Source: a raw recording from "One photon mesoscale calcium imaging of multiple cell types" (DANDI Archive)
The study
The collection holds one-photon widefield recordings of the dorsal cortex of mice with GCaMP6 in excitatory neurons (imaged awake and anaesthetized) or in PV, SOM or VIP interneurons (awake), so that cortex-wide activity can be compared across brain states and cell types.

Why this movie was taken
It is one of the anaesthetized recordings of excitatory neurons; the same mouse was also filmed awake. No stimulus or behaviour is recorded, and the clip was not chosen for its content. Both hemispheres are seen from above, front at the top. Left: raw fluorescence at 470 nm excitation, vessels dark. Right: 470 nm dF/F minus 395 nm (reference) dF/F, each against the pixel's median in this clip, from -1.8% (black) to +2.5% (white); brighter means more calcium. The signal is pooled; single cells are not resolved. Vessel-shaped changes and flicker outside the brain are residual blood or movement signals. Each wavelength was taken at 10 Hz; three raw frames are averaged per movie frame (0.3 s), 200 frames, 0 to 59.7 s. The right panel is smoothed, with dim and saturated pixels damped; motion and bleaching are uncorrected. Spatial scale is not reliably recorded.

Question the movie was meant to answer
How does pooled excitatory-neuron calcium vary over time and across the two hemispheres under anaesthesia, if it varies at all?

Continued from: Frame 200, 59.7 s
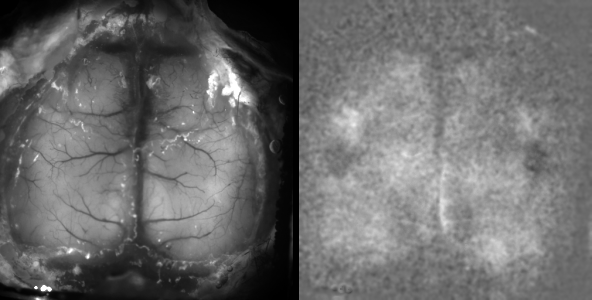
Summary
Excitatory neurons excite one another locally and across the corpus callosum, exchange signals with the thalamus and are restrained by interneurons. Their pooled GCaMP6 signal, which lags spiking, moved repeatedly between low- and high-calcium phases that resemble down and up states. About 18 broad active phases recurred roughly every 3 s, most strongly at 41.1 and 57.9 s. Quiet phases shared by both hemispheres came between, for example at 7.8, 18.6, 26.7, 35.7 and 42.3 s. Small populations often fired first, commonly at mirrored lateral or anterolateral sites (probably somatosensory and motor). Within 0.3 to 0.6 s medial and posterior cortex then became active while the lateral sites fell near or below their median (10.8, 17.7, 25.8, 29.4, 41.1 s). Posterior midline populations, probably retrosplenial, sometimes fired alone (14.4, 32.7, 51.0 s) and sometimes with the rest. They usually quieted first: in 16 of the 18 broad phases they fell more than central cortex in the next frame (for example 11.1, 14.1, 26.4, 44.4 s). A further active phase was under way when the clip ended (59.7 s). Local recurrent excitation probably builds each burst, while potassium currents, synaptic fatigue, inhibition or lost input probably end it.

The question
The movie answers this partly. Pooled excitatory calcium clearly varies under anaesthesia, with changes of up to 1.5% of baseline averaged over cortex within 0.3 s, too fast for blood volume alone. A slower rise of about 1% over the minute could be bleaching or blood, so depths early and late are not strictly comparable. The hemispheres share most of the variation: their averages correlate at 0.95. Sharing depends on the area. The paired retrosplenial strips correlate at 0.96, small lateral sites at only 0.56. A left focus lacks a partner at 5.7 s, the right arc leads at 36.0 s, and the left is low while a right focus is active at 55.8 s. The movie cannot show firing directly, separate callosal from thalamic coupling, or tell a travelling wave from successive triggering. In this mouse's awake clip the hemispheres correlate just as strongly, so bilateral sharing is not special to anaesthesia. Fluctuations at 0.2 to 0.6 Hz make up about half the variance here but a tenth in the awake clip. Two other anaesthetized mice gave about 30% and 14%, so this rhythm may depend on anaesthetic depth, which is not recorded.

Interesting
1. Lateral bursts often precede medial and posterior activity by 0.3 to 0.6 s. This could be a preferred recruitment path followed by local fatigue. I am fairly sure of the average order, which is not obligatory (4.8 and 16.2 s bursts led to none), and unsure of the cause. In isoflurane-anaesthetized rats, bursts start at shifting foci and cross cortex within about 100 ms (PMC7835516), faster than these frames resolve. Faster imaging, and silencing a lateral site, would test whether it drives later stages.

2. Probable retrosplenial cortex follows partly its own timing. It is active while lateral cortex is low (30.6, 51.0, 53.1 s), low during lateral bursts (40.5, 52.8 s), tends to fire before central cortex and drops out first. It may receive separate thalamic input or stronger inhibition. I am fairly sure of the pattern, less of the area's identity. In other mice, retrosplenial coactivation dominates under deeper isoflurane (PMC11116703). Atlas registration and anterior thalamic silencing would test this.

3. Mirrored lateral populations can differ in strength or start. Neither hemisphere leads on average, although left lateral bursts are more often the stronger, which could reflect labelling or illumination. Callosal coupling may bias rather than force shared activity. Comparing interhemispheric lags before and after callosal silencing would help.

